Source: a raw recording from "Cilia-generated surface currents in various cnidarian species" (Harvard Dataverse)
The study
Live cnidarians of many groups (corals, anemones, octocorals, hydrozoans, jellyfish and others) were filmed after a concentrated suspension of fluorescent beads was applied, to trace any water movement along the body surface. There are usually three specimens or colonies per species; no treatments or controls are recorded.

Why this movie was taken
It is one recording of that survey, showing live colony #2 of Isis hippuris, a gorgonian octocoral whose branches bear retractile eight-tentacled polyps. Beads are 63-75 µm; when they were applied is not recorded. It is a magnified colour-camera view under red fluorescence lighting. Beads are bright dots, clumps or clouds, and discs when out of focus; glow enlarges them. Cilia are not labelled and no tissue stain is recorded. The round black border is the edge of the optics. Orientation and µm/pixel are unknown. The excerpt, chosen for a steady view, has 300 frames 0.1668 s apart, from 50.0 to 99.9 s of a 166 s video (one frame in 5 kept, gamma 0.7). Beads can also move by sinking, leftover flow or the animal's own movements, and can stick in mucus; view shifts and focus or brightness changes can come from the camera or operator.

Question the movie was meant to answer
Do beads on or near the colony's surface move, and if so where, in which direction and how fast?

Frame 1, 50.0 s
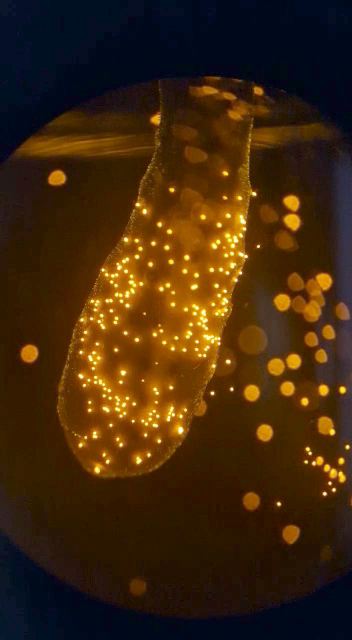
The subject is a blunt branch tip of Isis hippuris, a colony of small polyps embedded in shared tissue, the coenenchyme, over a jointed axis of calcareous internodes and horny nodes. In octocorals generally, gastrodermal canals link the polyps, mineral sclerites stiffen the tissue, and each polyp can extend eight pinnate tentacles to feed or withdraw into the coenenchyme. The outer epidermis secretes mucus and, in many cnidarians, bears cilia that can drive water and particles along the surface. The beads test whether this colony makes such a current. At 63-75 µm they are far larger than a cilium, so they would report the flow or mucus carrying them, not single beats.

The colony now appears contracted: no tentacle crown projects from its smooth outline, so its polyps are probably withdrawn, although small or out-of-focus ones could be missed. The finely speckled rim probably marks sclerite-rich coenenchyme. Many sharp beads lie over the branch face, scattered and in loose clusters, consistent with beads resting on the surface or held in mucus. The blurred discs beside the branch are beads at other depths. A single frame cannot show transport; ciliary flow would need beads to travel relative to the branch, distinct from sinking or shared drift.

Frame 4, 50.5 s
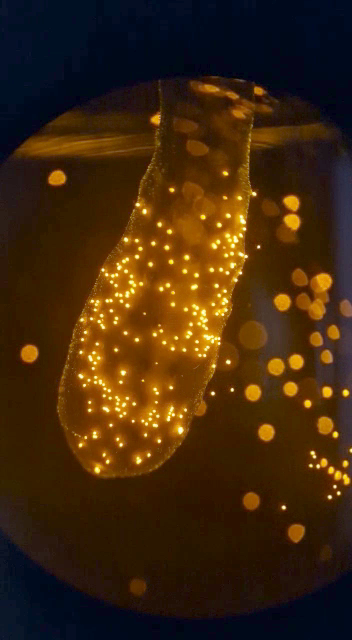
The branch surface carries its beads nowhere over this half second. The sharp beads and clusters on its face keep their places relative to one another and to the sclerite-speckled rim, and even the few small beads just off one flank barely shift. The coenenchyme, or mucus on it, is probably holding them. Too little time has passed to rule out slow ciliary or mucus transport, and the branch shows no bending or polyp emergence.

The water beside the branch is moving. A loose group of beads well away from the tip drifts outward and slightly tipward together, by a few percent of a branch width, while several blurred beads near or overlapping the branch shift toward its base. Other suspended beads hardly move. Motion that differs with position and depth argues against a view shift and suggests slow circulation, probably leftover flow or convection. A current driven by the colony is possible, but nothing here traces it to the epidermis.

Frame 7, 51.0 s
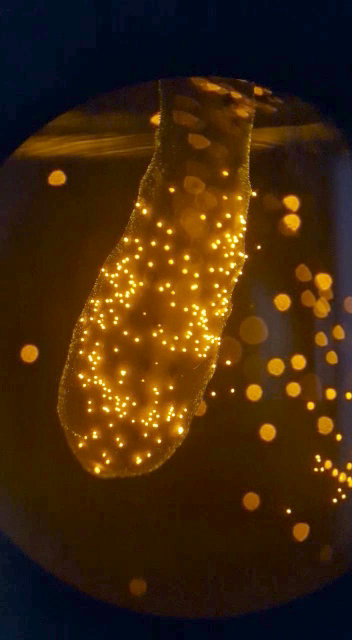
The branch still moves no beads along its surface: over about a second, the beads on the coenenchyme have kept their spacing, and the outline shows neither contraction nor an emerging polyp. The tissue or its mucus probably still holds them, though slower creep would not show yet.

The surrounding water keeps its earlier pattern. The sharp beads far from the flank advance outward and slightly tipward by roughly one glow-enlarged bead diameter in half a second. Scaled from the spacing of touching beads, that is about 0.2 mm/s. Blurred beads beside and overlapping the branch continue toward its base. Sharp beads just off the flank, in similar focus, barely advance. If epidermal cilia drove this drift, near-surface beads should be among the fastest, so the contrast favours background circulation slowed by drag at the branch, although mucus threads could also tether those near beads. Several blurred beads stay exactly still among moving ones and may be stuck to the vessel wall.

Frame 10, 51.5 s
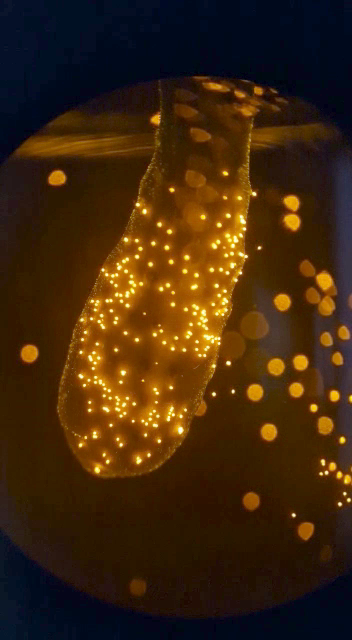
The coenenchyme still holds its beads, now over about 1.5 s: the clusters on the branch face keep their arrangement down to single beads. The rim shows no contraction, and no tentacles or polyps emerge. Any ciliary or mucus transport here is therefore too slow to detect so far, though beads stuck in mucus would not report water slipping past them.

Bead motion in the water stays smooth, without pulses that would suggest a polyp or tissue twitch. Far from the flank, the sharp group continues outward and tipward, while blurred beads farther toward the base move outward or slightly baseward. Blurred beads visible across the branch face, probably nearer the camera, glide toward the base without dragging the sharp beads beneath them. Sharp beads just off the flank advance little, if at all. Flow that diverges with place and depth, and is weakest in focus beside the tissue, still favours background circulation over epidermal pumping, although a current driven elsewhere on the colony remains possible.

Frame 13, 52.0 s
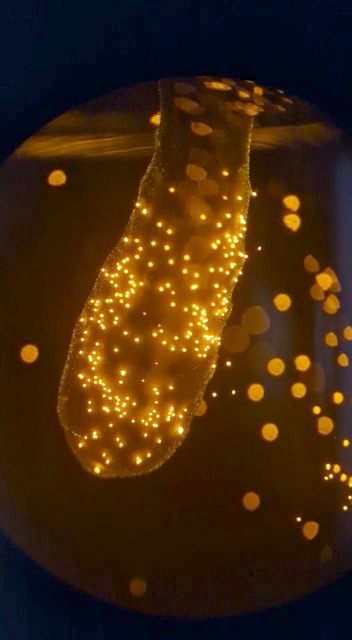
The branch's surface still carries no beads after two seconds: those on the coenenchyme keep their arrangement, and neither tissue contraction nor polyp emergence is visible. With the tissue this still, muscular movement of the colony is unlikely to be stirring the water.

The water keeps moving steadily. Well away from the flank, the sharp group again advances about a bead diameter outward and tipward, while blurred beads farther toward the base go outward and baseward, so the stream fans apart. At middle distances beads advance only slightly or not at all, and the sharp ones just off the flank barely move. This slowing toward the tissue weakens the case for epidermal cilia driving the flow here, and fits background circulation held back by drag. Two very blurred beads beside the flank do move clearly toward the base, but they lie at another depth, so they need not sample water touching the epidermis. A slow ciliary current there, or one hidden from view, remains possible.

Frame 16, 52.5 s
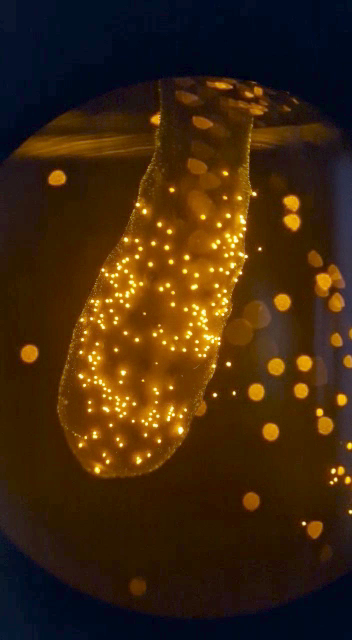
The coenenchyme keeps the beads on it in place to within a small fraction of a bead after 2.5 seconds, and the branch stays still, with no polyp emerging. The beads there are probably still settled on the tissue or bound in its mucus, so they cannot tell us whether cilia are slipping water past them.

Around the branch, the sharp beads just off the flank advance almost nothing, while the far sharp group covers about one bead diameter outward and slightly tipward. That contrast again looks more like drag from a stationary branch than a current pushed by its epidermis. The blurred beads at middle distance are poorer evidence: their outward creep is dying away with time, as it would if they were settling against the vessel wall. The two large, blurred beads beside the flank, at another depth, travel baseward while edging away from the tissue, somewhat slower than the far group. Because beads move both tipward and baseward at once, sinking alone cannot explain the drift. Slow circulation probably dominates, though its source remains unseen.

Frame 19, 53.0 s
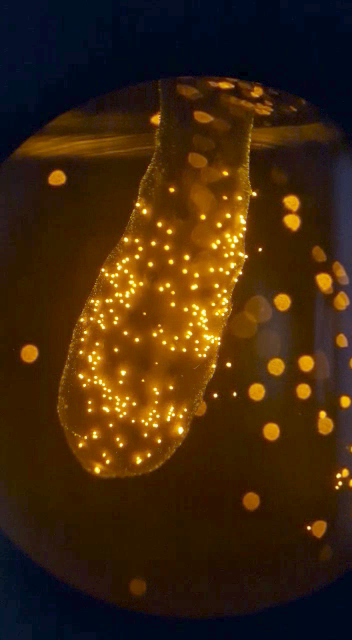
The coenenchyme carries no sheet of beads, and the branch neither contracts nor extends a polyp. One bead near the flank opposite the drifting group has just begun to slip outward and tipward over the tissue. It has gone about a fifth of a bead, at roughly 15 µm/s, while its neighbours stay put. A single bead letting go suggests loose attachment or rolling more than a moving mucus layer, which should take neighbours with it. In black corals, epidermal cilia drive near-surface water at about 270-340 µm/s on average (PMC13319206), but beads held in mucus or resting on tissue would not report water slipping past them.

The water continues its steady, fanning drift. Far from the flank, the sharp group moves about a bead diameter outward and tipward, while the large blurred pair beside the branch moves baseward and slightly outward. Sharp beads just off the flank shift only marginally. Farther out, one small bead creeps past a larger, blurred one that stays put, so drift differs between depths or the larger bead is stuck. Background circulation still fits better than local epidermal pumping.

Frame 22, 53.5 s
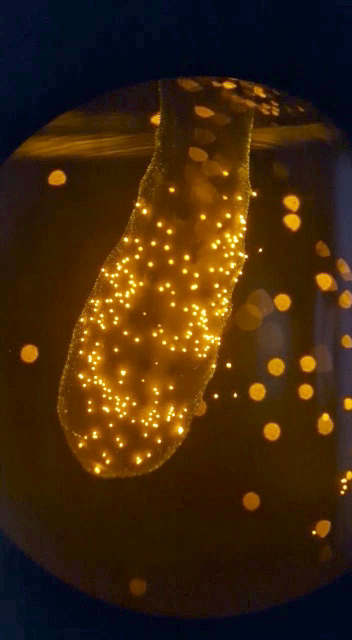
The coenenchyme holds almost all its beads for another half second, neither contracting nor opening a polyp. The single slipping bead near the opposite flank moves on by a few micrometres, outward and tipward, without shifting its neighbours, so there is still no sign of a shared mucus layer moving. Water could slip past the beads that stay stuck.

The water keeps its fanning drift without pulses. The far sharp group moves about a bead diameter outward and tipward, while the large blurred pair beside the branch, and blurred beads overlapping it nearer the base, go baseward. Sharp beads just off the flank barely shift. Among similarly blurred beads, the two farther out creep outward while those closer to the branch hardly move. All of these are slowing where they are, so they are probably settling against the vessel, and the contrast says little about drag from the branch. One small bead slides tipward over a larger blurred one that stays fixed, as a stuck bead would. Nothing ties this circulation to epidermal cilia.

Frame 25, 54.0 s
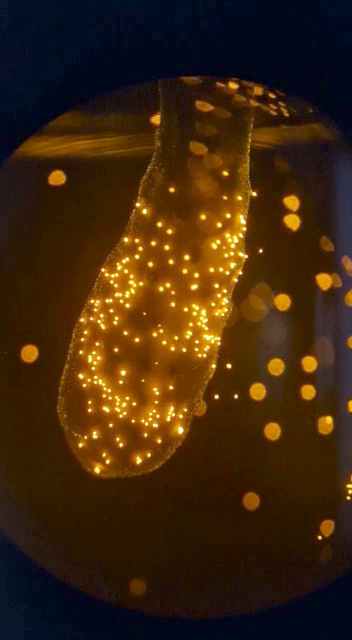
The coenenchyme still holds nearly all its beads after four seconds, and the branch neither contracts nor shows a polyp. The one slipping bead near the opposite flank has now moved about 25 µm outward and tipward, and it is slowing. Its neighbours have not moved, so this looks like local rolling or loosening, not transport across the tissue.

The water continues its steady circulation. Blurred beads overlapping the branch's upper part glide toward the base, as does the large blurred pair beside it, while a cluster beyond the faint band crossing the base slides outward, away from the branch axis. Far from the flank, the sharp beads go outward and tipward. Baseward flow turning outward would suit a slow recirculating loop, such as leftover flow or convection, but the band may be the waterline, and beads beyond it could be reflections, so that turn is a guess.

One far blurred bead has slid outward off a partner that stays put, again suggesting some beads are stuck to the vessel. Sharp beads just off the flank barely shift, so the epidermis still does not look like the driver here.

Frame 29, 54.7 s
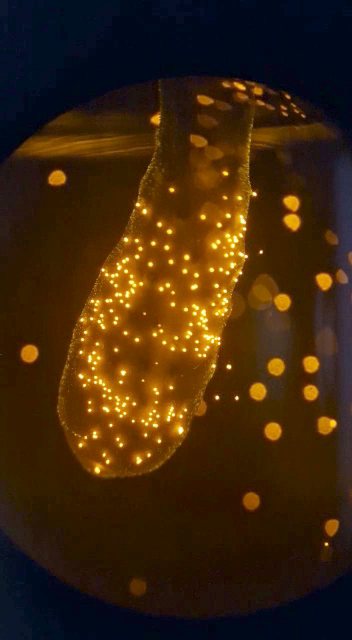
The coenenchyme still holds nearly all its beads after nearly five seconds, and the branch shows no contraction or emerging polyp. The bead that slipped near the opposite flank has almost stopped, about 30 µm from where it began, or nearly half a bead. The rest keep their places, so their beads or mucus layer probably move at no more than a few µm/s, though water could slip past them.

The water keeps circulating steadily. A faint, blurred bead that overlapped the flank is now emerging beside it, following the blurred pair baseward and outward at a similar pace. Crossing the branch edge without slowing suggests that it travels clear of the tissue, probably nearer the camera, so it says little about flow at the epidermis. Sharp beads just off the flank still advance only a fraction of their width.

The far sharp group has drifted out of view, but a lone sharp bead near it continues outward and tipward. The paired beads nearer the base stay fixed, probably stuck to the vessel. Background circulation remains the better explanation.

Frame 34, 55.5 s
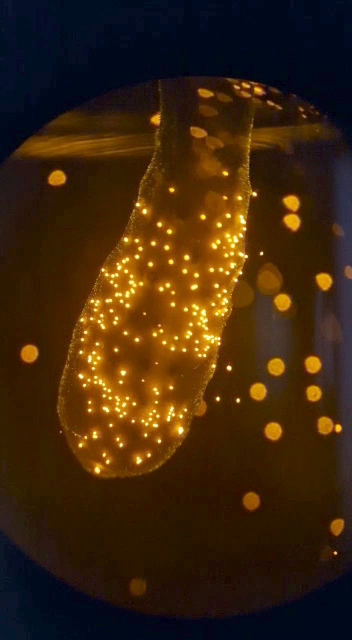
The coenenchyme still holds nearly all its beads after about 5.5 seconds, with no contraction or polyp emergence. The one that slipped has come to rest again.

Just off the flank near the tip, the water does carry beads over this longer interval: the sharp ones creep mostly tipward by roughly half a bead, while a bead touching the rim nearer the base stays fixed. "Barely moving" therefore now looks like a slow drift. Sinking, background flow or weak ciliary pumping could each cause it, and sinking fits only if the tip points down.

A small particle crosses the opposite rim near the tip, heading tipward. It glided over the branch face as a blurred disc and sharpened on the way, so it probably came from nearer the camera and is not riding on the tissue.

Farther out on the first flank, the lone sharp bead travels several times as far as the near ones, outward and tipward, and the large blurred pair moves about as fast baseward and outward. Speed still rises away from the tissue and opposite directions coexist, so background circulation slowed by drag remains the better explanation.

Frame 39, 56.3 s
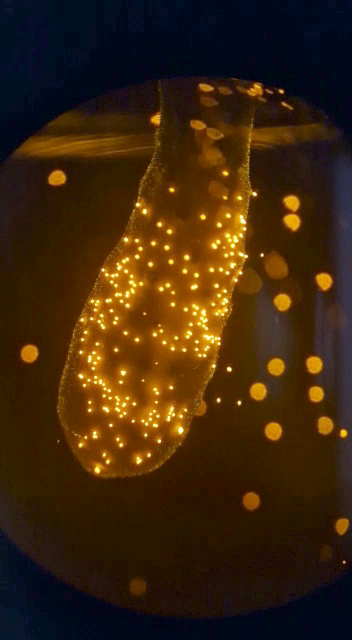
The coenenchyme still holds nearly all its beads at about 6 s, with no contraction or polyp emergence. Two beads, one on each half of the face, have just begun to creep toward their nearer rim by a small fraction of a bead, too few and too scattered to be a moving sheet of mucus.

Beside the opposite flank, close to the tip, the water carries the small faint particle that crossed the rim. It goes tipward and slightly clear of the tissue by about two bead diameters in 0.8 s, close to 0.2 mm/s. This qualifies my earlier reading that water beside the branch is slow, which rested on the other flank. The particle could be sinking or riding the background flow at another depth; a local ciliary current is also possible, but one faint particle cannot establish it.

On the flank followed so far, sharp beads creep outward and tipward by only a fraction of a bead, while sharp ones far away cover one to two diameters and the large blurred pair keeps moving baseward and outward. Background circulation still explains these opposing directions best, but drag at the tissue is now a less general explanation.

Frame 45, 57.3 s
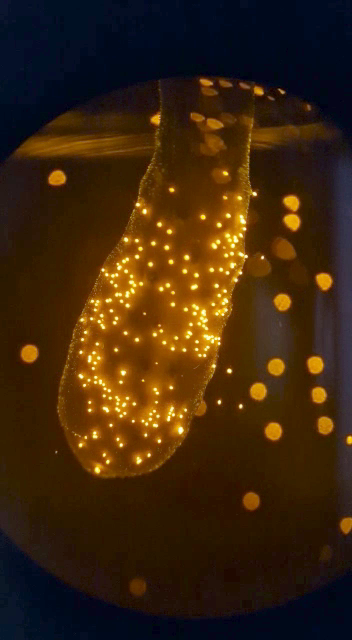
The coenenchyme still holds nearly all its beads after more than seven seconds, and the branch neither contracts nor opens a polyp. The two creeping beads continue toward their nearer rims at a few µm/s, and each moves alone.

The faint particle beside the opposite flank continues tipward by about two bead diameters. As the tip tapers inward, the particle does not follow the rim, and its gap from the tissue widens. It is therefore probably sinking or carried by free water rather than by a ciliary layer bound to the epidermis, although its depth is unknown.

On the other flank, a sharp bead just off the rim creeps tipward by a fraction of its width, while the large blurred pair nearby travels steadily baseward and outward. A blurred bead over the branch also glides baseward past fixed beads. Opposite drift at different depths fits a slow overturning circulation, perhaps convection from lamp warmth, with sinking possibly adding to the tipward motion. A weak epidermal current cannot be excluded.

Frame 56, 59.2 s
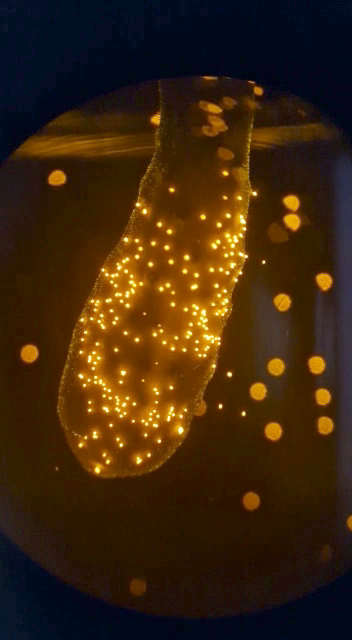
The coenenchyme still carries no sheet of beads after more than nine seconds, and no polyp opens. Three separate beads now edge over it by about 6-13 µm in two seconds, two toward their nearer rims and one tipward toward a neighbour. Most others stay fixed, so the beads are probably loosening or rolling one by one, while mucus or weight holds the rest.

The water next to the branch shows a clearer pattern over these two seconds. All the sharp beads just off the flank creep tipward: those nearest the rim move by under a diameter or so, the one farther out by more than a diameter and also outward. Sinking alone should move similar beads about equally, so this gradient again suggests flow slowed by tissue drag, though depth differences may contribute. The faint particle on the opposite side continues straight tipward as the rim curves away, so it is not following the epidermis.

Blurred beads, probably nearer the camera, travel baseward several times faster. One slides over a fixed pair without displacing it, supporting that pair being stuck to the vessel. Slow overturning circulation still fits best.

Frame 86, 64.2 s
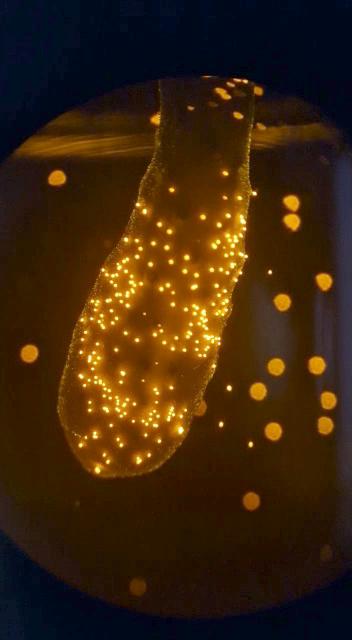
The coenenchyme still keeps most beads fixed after 14 seconds, and no polyp opens. A few slip singly at about 2-6 µm/s: one near the opposite flank goes about 25 µm toward the rim, one near the first flank finishes sliding onto its neighbour, and a third stops against the bead beside it. A fourth starts tipward. Slips that end at a neighbour look more like rolling or settling on the tissue than a ciliary sheet, which should move beads together.

The water now looks like a slow loop that turns over in depth. Blurred beads over the branch near the base still travel baseward, but they slow to about half speed and sharpen as they go. Fixed blurred beads keep their focus, so these beads are probably changing depth, although clipping at the edge of the optics may add to their shrinking. Near them, a small bead comes into focus and starts tipward. The sharp beads off the flank drift tipward, the outermost fastest and accelerating.

The faint particle past the opposite flank bends inward beyond the tip and blurs, which makes sinking alone less likely. Convection or leftover flow fits this loop; epidermal cilia could contribute, but nothing ties the flow to them.

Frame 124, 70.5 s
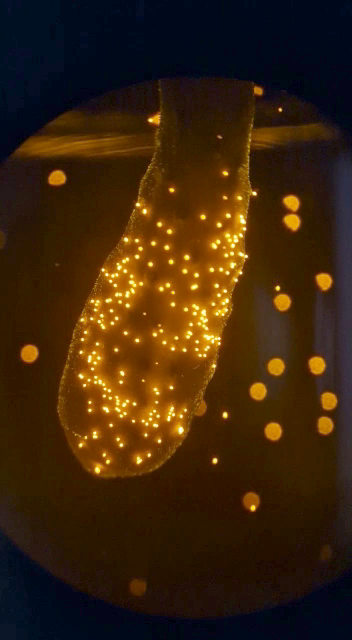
The coenenchyme still holds most beads, and no polyp opens; after 20 s most have stayed within a few µm, well under 1 µm/s. A minority slips. One bead continues tipward by about 25 µm, another moves some 20 µm toward the nearer flank and tipward, and several shift by about 15 µm, each at its own time.

Free water streams along the branch toward and past its tip. Two sharp beads off the flank move tipward by about five or six diameters in 6 s, while the one farther out covers about eleven (near 0.17 mm/s), so flow is still slower nearer the tissue. The inner two also bend slightly inward, as the faint particle opposite did, but less than the rim tapers. This suggests streamlines closing behind a blunt obstacle more than a layer driven along the epidermis.

Near the base, most beads veer outward across the flank and speed up. My earlier tipward bead levels off toward the opposite flank instead, while another heads tipward over the branch. The circulation is therefore more branched than one simple loop; reflections could confuse paths beyond the faint band. Convection or leftover flow remains likeliest.

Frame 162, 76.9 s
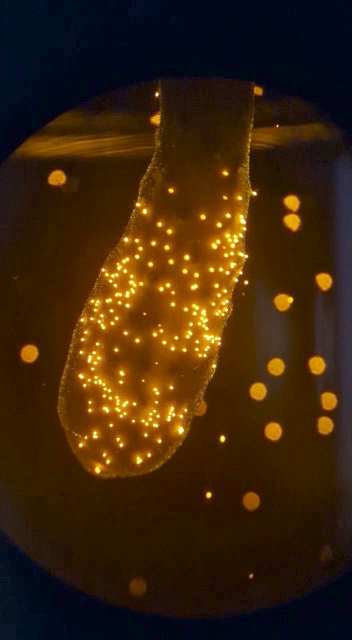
The coenenchyme lets particles go during these seconds. At about 72.5 s a sharp bead lodged among others on the flank, some way toward the base, lifts off and leaves across the rim outward and baseward at roughly 80 µm/s. A dimmer, irregular particle from the cluster beside it follows within a second or so. They travel in file, so a mucus strand might link them, though that is a guess. Flow at the flank, a loosened mucus hold or local ciliary sweeping could each free them. Most other beads stay fixed, two slow slides on the face come to rest, and no polyp opens.

Near the tip, the water still streams the other way. Three sharp beads travel tipward by roughly four, six and eleven diameters, slowest nearest the tissue and slightly decelerating. The inner two bend gently inward but pass beyond the tip instead of wrapping around it, as free water leaving an obstacle would.

Beside the opposite flank, a blurred bead moves inward and baseward while a small faint particle moves outward. These opposing paths rule out sinking alone and still favour convection or leftover flow over one coordinated epidermal current, although the bead leaving baseward shows that flow close to the tissue need not match the stream farther out.

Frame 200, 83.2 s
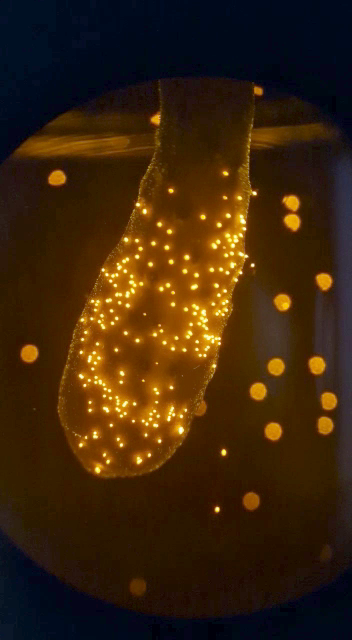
The coenenchyme releases no more beads, slips on its face have stopped, and no polyp opens, so after 33 s most beads still sit where they began.

The tipward stream is fading and turning away from the branch. Of the two sharp beads in open water near the tip, the one farther along moves tipward steadily at first, then almost stops that motion and curves outward; the other also slows and begins to edge outward. The outermost bends outward too before leaving view. Off the opposite flank, a small faint particle that had been running tipward slows almost to a halt as well, so both sides of the branch lose the stream together. I read the earlier inward bend as flow closing behind the tip, but this turn makes that less likely. It also argues against sinking alone, because a steadily settling bead should not stall in open water.

Nearer the base, the bead that left the flank travels about four diameters baseward and slightly outward, slowing. Opposite drift along one flank, changing within seconds, fits unsteady convection or leftover flow better than a sustained, one-way epidermal current, though weak local pumping remains possible.

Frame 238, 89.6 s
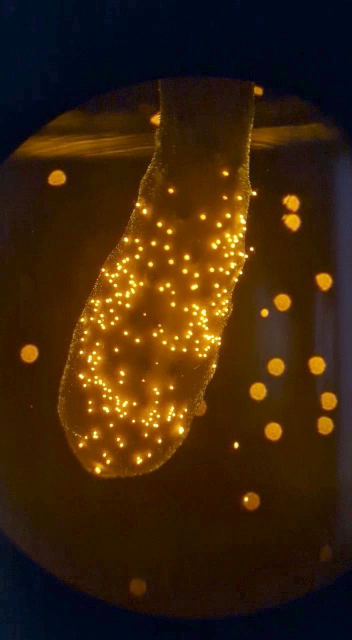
The coenenchyme keeps its remaining beads in place after nearly 40 s, with no new slips, and no polyp opens.

The water near the tip has now reversed along the branch's length. The two sharp beads that were stalling swing outward and then baseward, speeding up: the one farther from the tissue covers about five diameters, the other two to three. Settling beads would not turn back this way, so changing flow must carry them. The faint particle off the opposite flank stalls and starts back baseward over the same seconds, so the reversal spans both sides of the branch.

Nearer the base, the bead released from the flank continues baseward by about four diameters, passing a fixed bead on the rim without displacing it. Between these sites, a slightly blurred bead, at another depth, comes clear of a stuck one and drifts inward toward the flank, slowing. Inward and outward flow along one flank, reversing within seconds, fits drifting convection or leftover eddies. Steady ciliary pumping should hold its direction, although a weak contribution cannot be excluded.

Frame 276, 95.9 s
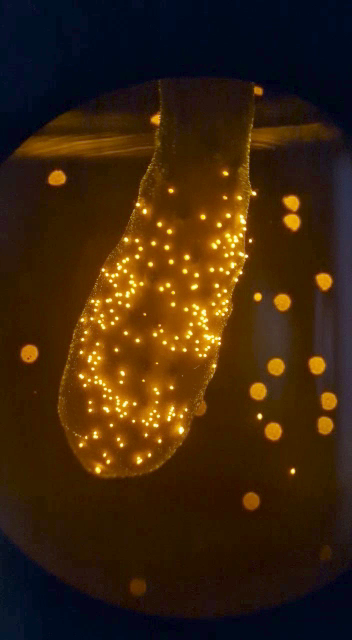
Baseward flow now prevails at all the depths I can follow off this flank, so the reversal seen at the tip is strengthening. The two sharp beads near the tip speed up baseward and outward, the farther one covering about nine diameters in 6 s (roughly 0.15 mm/s by the end) and the nearer six to seven. Closer to the base, the slightly blurred bead that was heading inward curves baseward and accelerates, while the one released from the rim creeps only one and a half to two diameters baseward, edging slightly inward. The faint particle off the opposite flank also gains speed baseward.

This shared direction could suggest a baseward epidermal current. Yet water near the tip ran tipward about 15 s ago and flow is still slowest beside the tissue, so large, unsteady convection or leftover flow fits better, with drag holding water back at the branch.

The coenenchyme keeps the beads left on it, and no polyp opens. After 46 s, most have stayed within a few µm, although water may slip past them.

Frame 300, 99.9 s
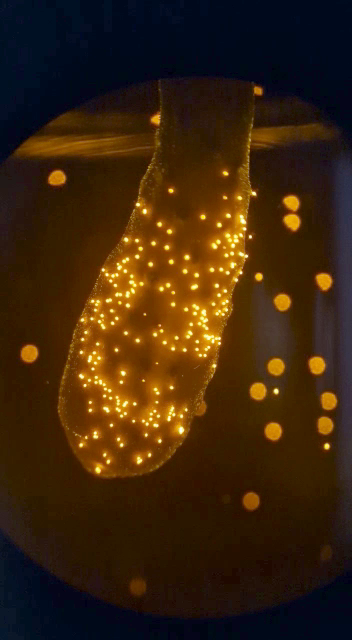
The water off this flank keeps running baseward and fanning outward, at a steady pace. Of the two sharp beads near the tip, the nearer covers about five diameters in 4 s, mostly baseward. The farther covers seven to eight (about 0.16 mm/s), now more outward than baseward. The slightly blurred bead speeds up baseward, while the one released from the rim creeps less than a diameter. Speed again rises with distance from the tissue and paths spread away from it, as in bulk circulation dragged by a stationary branch. A current driven by epidermal cilia should instead be strong near the surface.

Through 50 s the coenenchyme has kept most of its beads within a few µm, and no polyp has opened. The exceptions are a few beads that slid singly by up to about one diameter and two particles that left the flank, which do not add up to a moving sheet. Suspended beads moved, but with reversing directions that probably reflect convection or leftover flow. Water slipping past stuck beads, or weak ciliary flow very close to the epidermis, remains untested.

